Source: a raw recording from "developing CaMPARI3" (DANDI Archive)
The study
CaMPARI is a fluorescent calcium sensor that violet light converts permanently from green to red while calcium is high, marking active neurons. Its fluorescence also dims reversibly when it binds calcium. To develop CaMPARI3, the authors expressed CaMPARI1 and candidate variants in mice with viral vectors and compared them by two-photon imaging of the living visual cortex.

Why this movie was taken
It is one of many recordings in that comparison, here CaMPARI1 from a local AAV injection (mouse C5, P60, primary visual cortex, 120 µm deep by the recording's name), excited at 950 nm. Whether stimuli were shown, and whether this was before or after photoconversion, is not stated. Left: fluorescence; a calcium rise makes it darker. Right: same area, fall below each pixel's 85th percentile in this clip, in noise units, so dimming is white. The clip has 150 frames, 0.2 s apart (29.8 s), each averaging 6 raw frames, smoothed over 0.30 s. Scale not recorded; the view is cropped and may be rotated or mirrored. The excerpt was placed to include the clearest local dip in the authors' traces, so is not random. Motion and bleaching are uncorrected; noise mottle, tissue movement, stray light and vessel shadows can also show.

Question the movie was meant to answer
Does CaMPARI1 fluorescence change over time in this field, and if so where, when and for how long?

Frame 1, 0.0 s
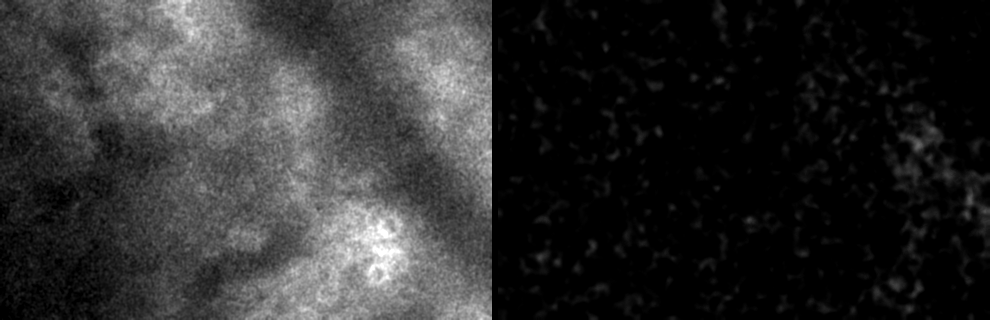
Neurons in the upper layers of mouse visual cortex are expressing CaMPARI1 from a local AAV injection. Two cell-sized rings in the brightest cluster are probably cell bodies with sensor in the cytoplasm and little in the nucleus. The diffuse glow around them is probably neuropil, the mesh of dendrites and axons too fine to resolve here. The broad dark diagonal band is probably a blood vessel or its shadow, and the narrower dark branch beside the cluster may be another.

When neurons fire, voltage-gated channels admit calcium, and synaptic input can also raise it in dendrites. Calcium binding to CaMPARI's calmodulin domain dims the fluorophore; as calcium is pumped out, brightness should return. This reversible dimming is separate from the permanent violet-driven conversion, and the movie tests whether it can be seen in living tissue.

At the start, most of the field sits near its bright reference level, so no widespread calcium rise is evident. A weak, patchy deficit runs along one flank of the large vessel, in tissue and at the vessel edge, with a fainter one near the ringed cells. This could be modest neuropil calcium, but vessel or tissue movement could produce the same pattern, and a single frame cannot separate them.

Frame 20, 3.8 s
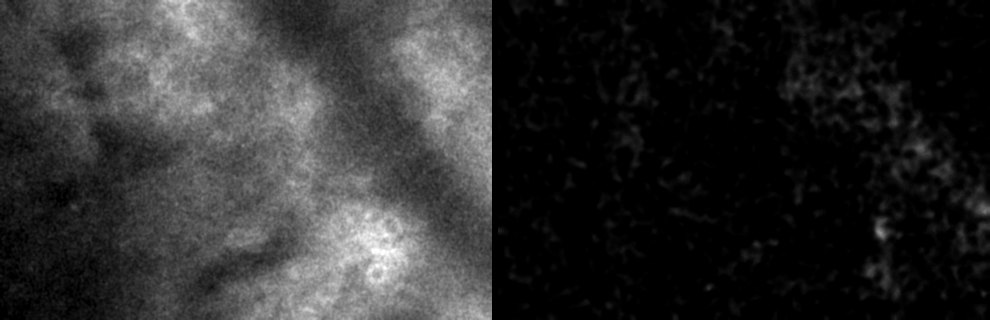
One of the two ringed neurons beside the vessel, the one farther from the lower edge of the field, probably begins a calcium rise. Its CaMPARI1 ring is clear through 2.2 s, then loses brightness and definition. A compact deficit is present by 2.8 to 3.0 s, and by 3.8 s the ring is about 8% dimmer against nearby tissue, so onset falls around 2.4 to 2.6 s with no recovery yet. If the cell is firing, calcium entering through voltage-gated channels is binding the sensor faster than pumps clear it. The neighbouring ring remains distinct, with only a weaker deficit along its side, and the tissue shifts sideways by well under a tenth of a cell's width, which argues against movement as the cause.

The deficit by the large vessel builds more gradually, spreading along it by about 2.0 s and then persisting patchily. Much of it now lies over the dark vessel band, whose interior dims by roughly a tenth while its edges stay in place. A change in depth, or in the light reaching the shadowed tissue, therefore seems likelier than a change in vessel diameter, although neuropil calcium is not excluded. The rest of the field shows no sustained dimming.

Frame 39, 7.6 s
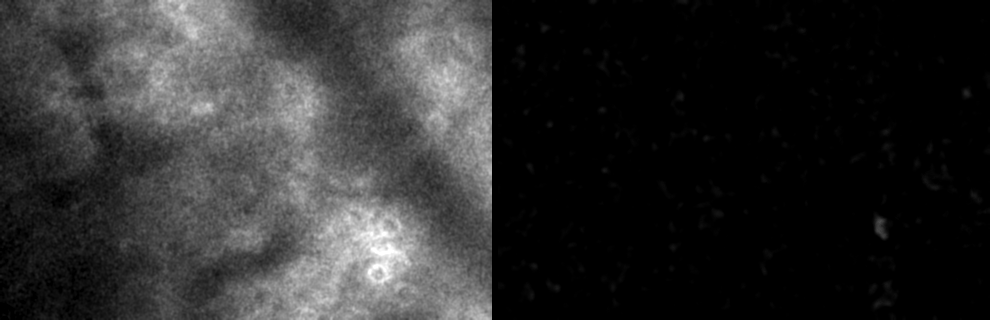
The neuron farther from the lower edge keeps its calcium raised for several seconds and probably begins to recover at the end. Its deficit weakens slightly at 4.4 s, grows to a strong plateau from about 5.6 to 7.0 s, when the ring is about 13% dimmer against nearby tissue, then drops clearly by 7.6 s without disappearing. At 5.6 s the dimming wraps around a spared centre, as expected if calcium-bound CaMPARI1 lies in cytoplasm around a nucleus with little sensor. More than four seconds of dimming suggests repeated firing, with calcium entry balancing extrusion, although slow release of calcium by the sensor may prolong it. The late fall would mean pumps are now winning.

The deficit along the large vessel fades between 4.4 and 5.6 s, while the neuron's strengthens. This separates the two and makes shared movement a poorer explanation for the cell. Its crescent is lopsided because the flank that was brightest at rest dims most, but the whole ring dims and neither edge brightens, as a sideways shift would require. The neighbouring ringed cell stays bright and distinct, so the sustained response appears confined to one neuron.

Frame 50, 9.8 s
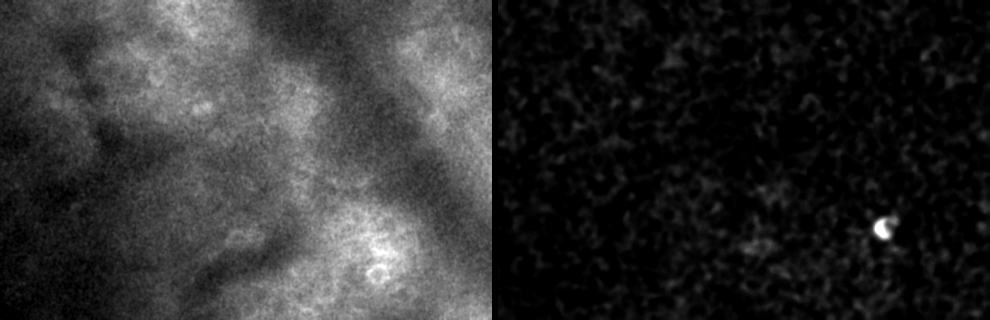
The same neuron probably enters a second, stronger calcium rise after clearing only about half of the first. Its dimming against nearby tissue falls from about 13% to 6% at 8.0 s, then climbs steeply from 8.4 to 9.0 s and is strongest, near 17%, at 9.4 to 9.8 s, with no clear return yet. A fast rise after incomplete recovery would fit a new burst of firing, with calcium entering before the sensor had fully released the last load. The deficit is again a crescent around a partly spared centre, as in cytoplasmic dimming.

A weak, mottled deficit also spreads from about 8.8 s and by 9.8 s covers tissue and vessel alike, with a slightly stronger patch beside the smaller dark branch. The field as a whole loses about 6% of its brightness over this time. Because the vessel is included, a shared change in focus, position or light is likelier than neuropil calcium alone. The neighbouring ring looks softer but keeps its brightness relative to its surroundings, and the responding neuron's loss is far larger and began before the broad change, so movement adds little to its dip.

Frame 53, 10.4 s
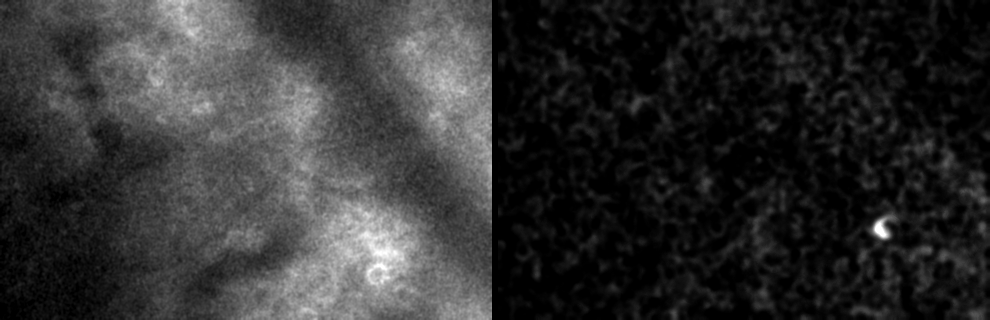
The same neuron passes the peak of its second calcium rise and begins to clear slowly. Its CaMPARI1 deficit still looks intense at 10.4 s, where the display is saturated, but dimming against nearby tissue has eased from about 17.5% at 9.6 s to about 13.5%, as the crescent thins, its upper arm fades and the spared centre opens. Calcium extrusion is probably starting to exceed entry, with slow release by the sensor holding the signal up. Dimming remains strongest on the flank whose ring was brightest at rest, so the uneven crescent probably reflects cytoplasm distributed unevenly around the nucleus.

The neighbouring ringed cell is bright and sharply defined again, so the softening noted at 9.8 s was not lasting, and a shared focus change is a poor explanation for the neuron's sustained dip. The weak patch beside the smaller dark branch fades, while a faint mottle builds around the lower large vessel and the tissue on both sides. Crossing vessel and tissue alike, it is more likely movement or a light change than neuropil calcium.

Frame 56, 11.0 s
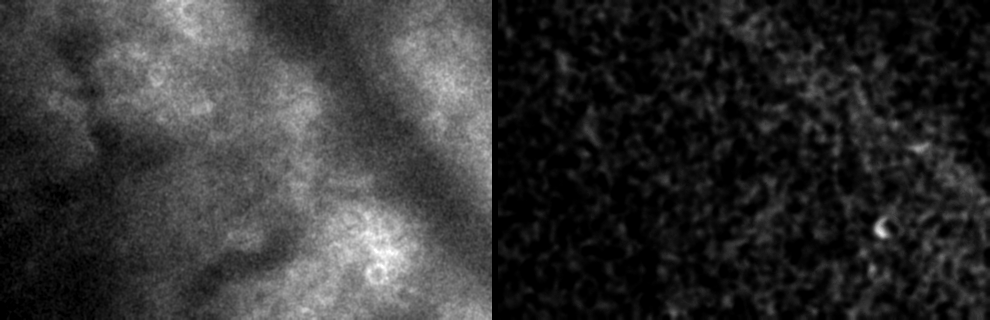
The responding neuron is clearing its second calcium load. Its CaMPARI1 deficit remains strong at 10.6 s, then weakens and thins through 10.8 and 11.0 s, by which time the dimming is close to half its peak. Calcium extrusion would now be outpacing entry, with release from the sensor perhaps setting the pace. The fall is slower than the steep rise between 8.4 and 9.0 s. Dimming still curves around a spared centre, strongest on the side that was brightest at rest. The neighbouring cell begins to show a small one-sided deficit from about 10.8 s, just above the mottle, while its ring stays distinct.

The weak deficit along the large vessel returns as a diagonal band, and a small wedge sharpens near the vessel's far edge by 10.8 to 11.0 s. The band fills the vessel's dark interior while its edges stay in place, so a change in depth or in the light reaching the shadowed tissue is likelier than a change in vessel diameter; neuropil calcium is not excluded. The wedge has no clear cell shape, so a neuronal source is not established.

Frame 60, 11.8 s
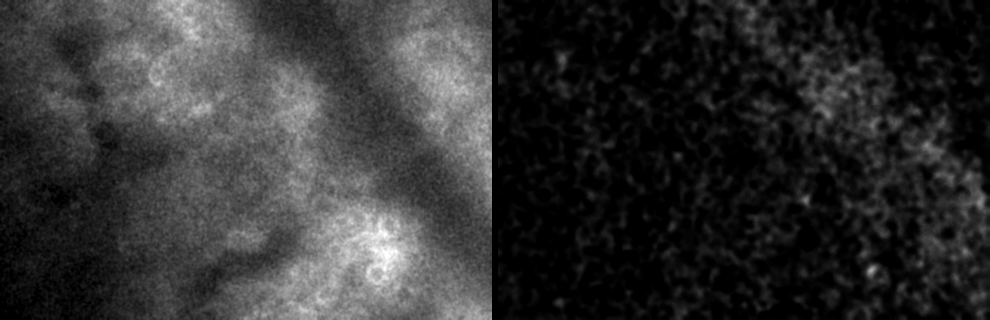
The responding neuron has now cleared more than three quarters of its second calcium load. Its crescent still stands out at 11.2 s, weakens sharply by 11.4 s and is barely above the mottle at 11.8 s, as its CaMPARI1 fluorescence recovers. The dimming halved about 1.5 s after its peak and fell fastest at the end. Firing has probably slowed or stopped, letting calcium extrusion and release from the sensor dominate; purified CaMPARI1 releases calcium at 0.29 per second, a half-time near 2.4 s (PMC6202339), so the sensor may well limit the recovery.

The neighbouring ringed cell dims by about 6% as this one recovers. A thin ring-shaped deficit outlines it by 11.4 to 11.6 s, leaving a small spot at 11.8 s. A modest cytoplasmic calcium rise would fit the ring, but the sensor-poor centre dims about as much as the rim, which fits a changed optical section at least as well.

Movement in depth is plausible because the deficit along the large vessel broadens and strengthens across its dark interior while the vessel's edges hold their place. The earlier wedge fades into this band. A tiny new deficit in tissue nearby is too small to assign to a cell body.

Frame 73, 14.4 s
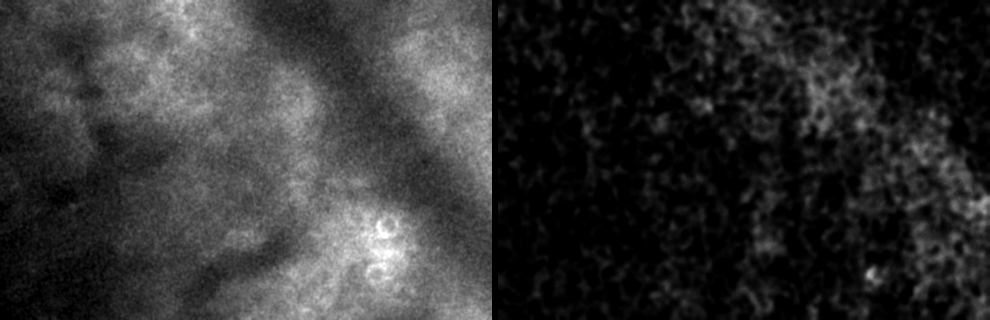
The neuron that dimmed twice is probably back near resting calcium. Its CaMPARI1 ring, still blurred at 11.8 s, re-forms around a dark centre by 12.6 s, regains its full brightness by about 13.6 s and stays distinct through 14.4 s, with no compact deficit. This completes the second recovery, and the absence of another dip suggests that calcium entry has fallen to a level its pumps can handle.

The neighbouring ringed cell behaves differently. Its small deficit weakens until about 12.6 to 13.2 s, then returns from 13.6 s and strengthens by 14.4 s, when the cell is about 6% dimmer. A modest calcium rise is possible, but the loss includes the cell's sensor-poor centre. Sideways drift is too small to produce it, so a change of optical section as the tissue moves fits at least as well.

The large vessel's deficit concentrates along its far edge around 12.2 to 13.2 s, then spreads again, while a faint streak appears near the smaller dark branch. Both favour slow tissue movement over neuropil calcium.

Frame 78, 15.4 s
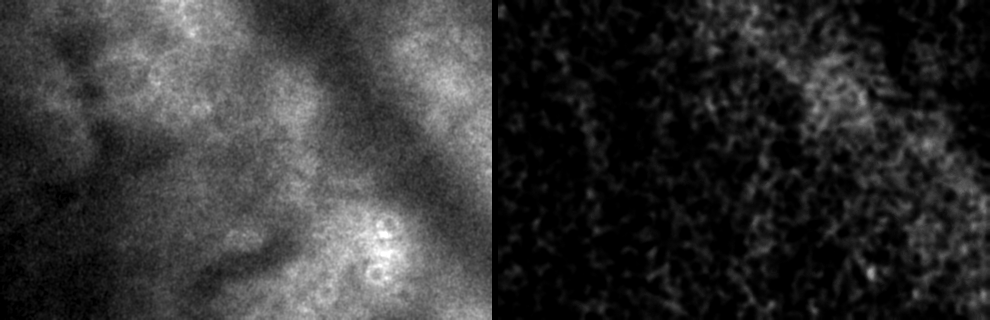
The neuron that dimmed twice stays probably near resting calcium for most of this second, with no compact CaMPARI1 deficit. Its ring changes slightly in form, with brighter bars across it by 15.2 to 15.4 s, and loses a little brightness in the last frame or two, too little to call a calcium rise on its own.

The neighbouring ringed cell keeps its one-sided deficit, which shrinks from a small crescent to a spot by 15.4 s while its ring tightens around a dark centre. Cytoplasmic calcium may be falling, but a changing optical section through the cell explains both features better. Across the field, another small ring, probably a cell body, becomes visible in tissue from about 14.8 s, which also suggests a slight depth shift.

The deficit over the large vessel gathers into a broad patch on its near side from 15.0 s as the lower part weakens. Together these changes favour tissue movement over new neuronal activity in the vessel band and the neighbouring cell.

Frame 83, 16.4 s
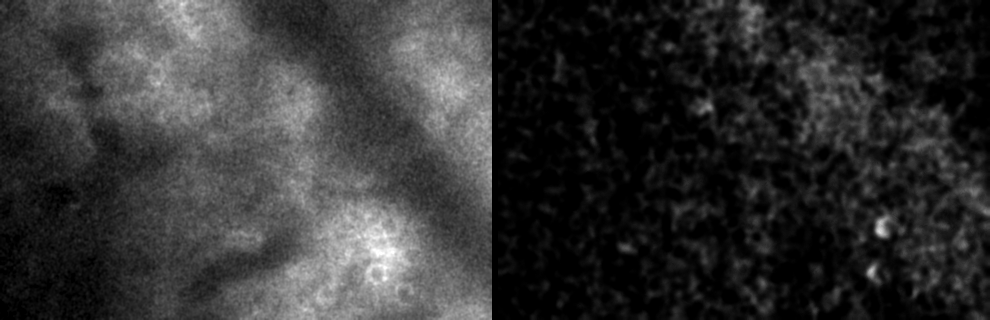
The neuron that dimmed twice probably begins a third calcium rise after about three quiet seconds. A faint CaMPARI1 deficit appears at 15.6 s, is compact by 15.8 s and grows into a bright crescent by 16.0 to 16.4 s, when the ring is about 10% dimmer, while the cell's ring loses its outline as in the earlier episodes. Renewed firing would let calcium enter faster than pumps remove it, and the return to the same cell supports intermittent activity there.

The neighbouring ringed cell complicates this. Its spot widens into a crescent from about 16.0 s, on the same side as the responding neuron's. A shared sideways shift could look like that, but the tissue barely moves over this second, and the neighbour's loss hardly changes while the first cell's grows steeply. A modest calcium rise in the neighbour remains possible.

The large vessel's patch grows weaker and more diffuse as the neuron dims, so the two again change separately. A tiny deficit in tissue farther away lies over a compact bright spot and is too small to assign to a cell.

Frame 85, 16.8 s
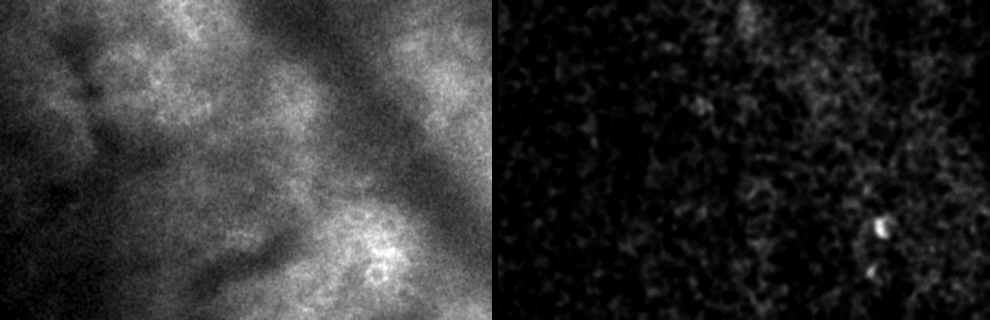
The neuron that dimmed three times is still holding calcium high in its third episode, with the rise levelling off. Its CaMPARI1 deficit is about as strong at 16.6 and 16.8 s as at 16.4 s, perhaps slightly stronger and more filled in, so calcium entry is probably now close to balancing extrusion, although slow calcium release by the sensor could also hold the signal up.

The neighbouring ringed cell moves the other way: its crescent weakens and shrinks toward a spot by 16.8 s while its ring stays distinct. This divergence makes a shared sideways shift an unlikely cause of the first cell's dip. The responding neuron's deficit is still strongest on one side, but that is the side whose ring is brightest at rest, and no part of the ring brightens in exchange.

The large vessel's patch continues to fade, and the tiny distant deficit in tissue weakens toward the mottle, leaving sustained strong dimming in just one cell.

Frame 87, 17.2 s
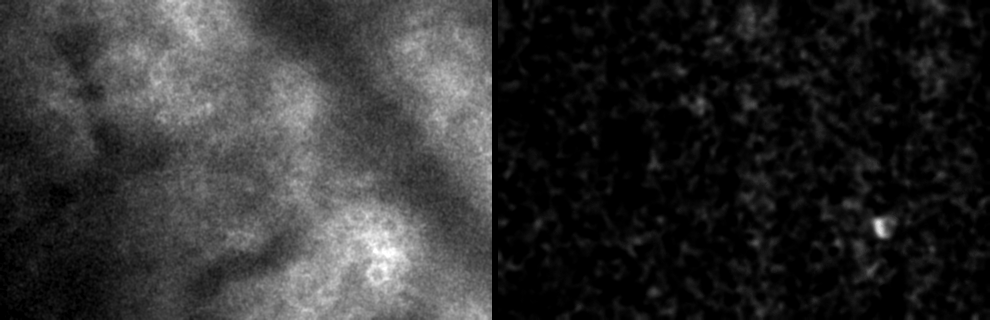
The same neuron keeps its calcium high in the third episode. Its CaMPARI1 deficit stays strong from 16.8 to 17.2 s, with at most a slight weakening at the end, so calcium entry and extrusion are probably still near balance, or slow calcium release by the sensor is sustaining the dimming. A fainter arm curving around the opposite side of the cell persists, as expected if calcium rises through the cytoplasm around a sensor-poor nucleus. The deficit is still much stronger on one side, where the ring is brightest at rest, which probably reflects uneven cytoplasm rather than a shift of the cell.

The neighbouring ringed cell, by contrast, brightens back: its spot weakens at 17.0 s and nearly merges with the mottle by 17.2 s, while its ring stays distinct. The diffuse deficit over the large vessel also fades away. With both possible signs of movement subsiding while the responding neuron stays dim, a calcium rise confined to that cell becomes the better explanation.

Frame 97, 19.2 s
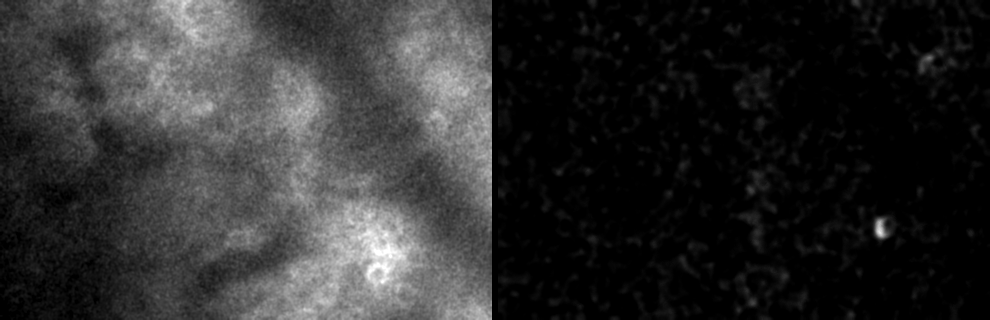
The responding neuron partly clears its third calcium load, then probably takes in more before it recovers. Its CaMPARI1 deficit weakens gradually from 17.2 to about 18.6 s, when well over half of the dimming remains, stays lower but distinct at 18.8 s, then strengthens again by 19.2 s to its earlier level. Extrusion probably outpaced entry for over a second until renewed firing reversed the balance, making this one long, fluctuating episode of more than three seconds. The fall is slower than the sharp end of the second episode.

The neighbouring ringed cell stays bright and distinct, its small deficit gone by about 18.4 s, and the large vessel shows no strong band. Shared movement therefore explains the late rise poorly. The crescent remains strongest on one side, as in this cell's earlier rises.

Across the large vessel, a faint, irregular deficit gathers in tissue by 18.8 to 19.2 s. A small bright ring emerges nearby, so a slight depth shift there is as plausible as calcium in a second cell.

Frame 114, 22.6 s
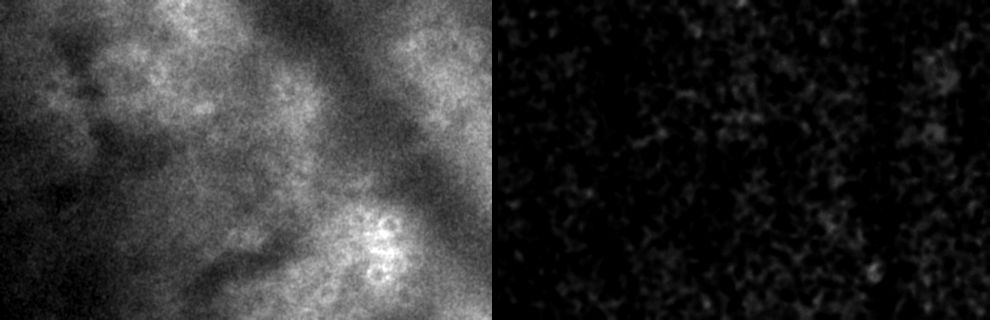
The responding neuron ends its third calcium episode and probably returns near rest. Its CaMPARI1 deficit strengthens slightly to 19.6 s, supporting the late calcium entry noted earlier, then weakens steadily through 20.4 and 20.8 s, leaving a faint trace at 21.4 s and none at 22.0 s. Over the same period its ring re-forms around a dark centre. The dimming lasted about six and a half seconds from its onset near 15.4 s, making this the longest episode. Firing has probably slowed or stopped, letting calcium extrusion and release from the sensor restore half of the lost brightness in about 1.6 s and nearly all of it by 22.0 s.

The neighbouring cell gains a weak, one-sided deficit by 22.6 s, while its ring stays visible. Mottle spreads across tissue and vessel at the same time, so a shared shift or light change is likelier than calcium. The diffuse deficit across the large vessel persists and broadens without forming a cell outline; slow neuropil calcium is possible, but a depth shift still fits.

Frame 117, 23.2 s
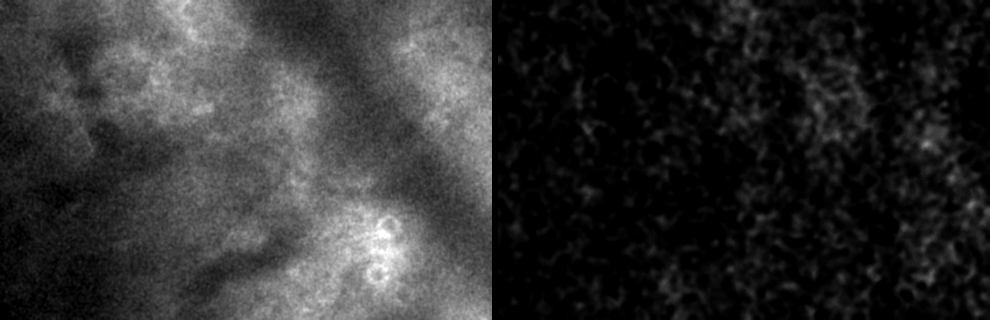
The neuron that dimmed three times probably stays near resting calcium: its CaMPARI1 ring remains open around a dark centre, with no compact deficit through 23.2 s. More than a second of quiet after its longest episode supports the recovery described earlier.

The neighbouring ringed cell brightens back. Its one-sided deficit persists at 22.8 s, weakens by 23.0 s and merges with the mottle by 23.2 s while its ring stays distinct. A brief, small calcium rise is possible, but so small and one-sided a dip fits slight displacement at least as well.

The main change is now around the large vessel. A diffuse deficit builds steadily over its near side, while the patch across it fades in its upper part and concentrates into a small spot by the far edge from 23.0 s. Another spot strengthens farther along the vessel. Because these deficits follow the vessel and none outlines a cell body, vessel or tissue movement remains likelier than calcium, although neuropil activity in the flanking tissue cannot be excluded.

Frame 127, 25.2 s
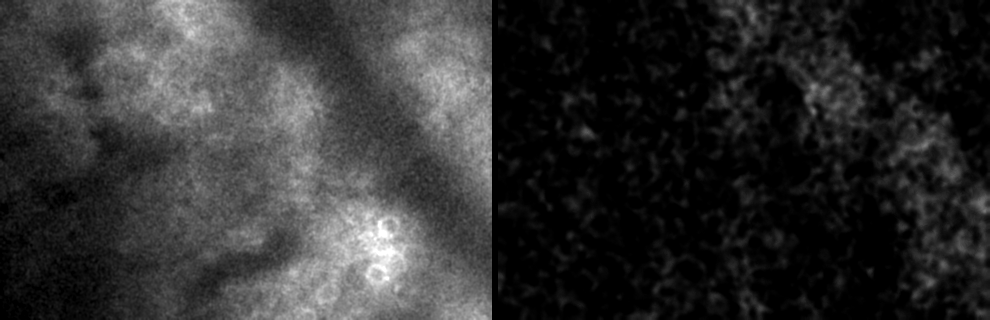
The neuron that dimmed three times probably stays near resting calcium: its CaMPARI1 ring persists with no compact deficit through 25.2 s, extending the quiet after its third episode to more than three seconds. The ring opens along part of its outline late in the interval, but without the loss of brightness seen in its calcium rises. The neighbouring ringed cell also stays bright and distinct.

The diffuse deficit along the large vessel keeps building. The separate spots merge by about 24.6 s into a broad, mottled patch over the vessel's lower part and bordering tissue, while the upper patch persists over the vessel and its near side. The vessel's dark interior dims slowly while its edges stay in place, so a change in depth or in the light reaching the shadowed tissue is likelier than a change in vessel diameter. Another small ring, probably a cell body, becomes clearer in the tissue toward the lower edge by 25.2 s, which would fit a slight depth shift, though neuropil calcium beside the vessel cannot be excluded.

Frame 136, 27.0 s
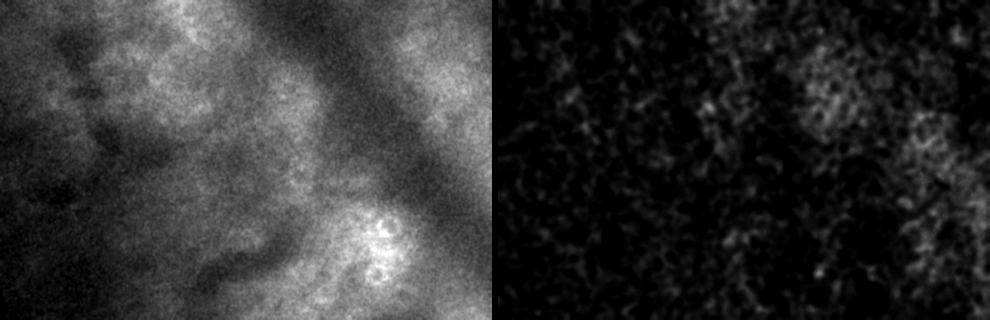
The neuron that dimmed three times probably stays near resting calcium, with no compact CaMPARI1 deficit through 27.0 s, now about five seconds after its last episode cleared. Its ring and the neighbour's both soften by 26.8 to 27.0 s, and the neighbour gains only a faint thin arc. Weak mottle spreads across much of the field at the same time, so a shared depth shift or light change explains this better than calcium entering both cells.

Two small deficits appear away from the large vessel at 26.8 to 27.0 s. One lies over a compact bright spot in tissue where a faint dip came and went earlier; the other begins at the edge of a faint ringed cell beside the smaller dark branch. Either could be local calcium, but both are weak.

The large vessel's deficits persist. Within the patch at its far edge, an arc is clearest from 25.6 to 26.0 s, loosens by 26.4 s and becomes a rough ring by 26.8 to 27.0 s. Cytoplasmic calcium could produce a ring, but this one is wider than the faint cell body it partly overlaps and is offset toward the vessel, so tissue movement remains likelier.

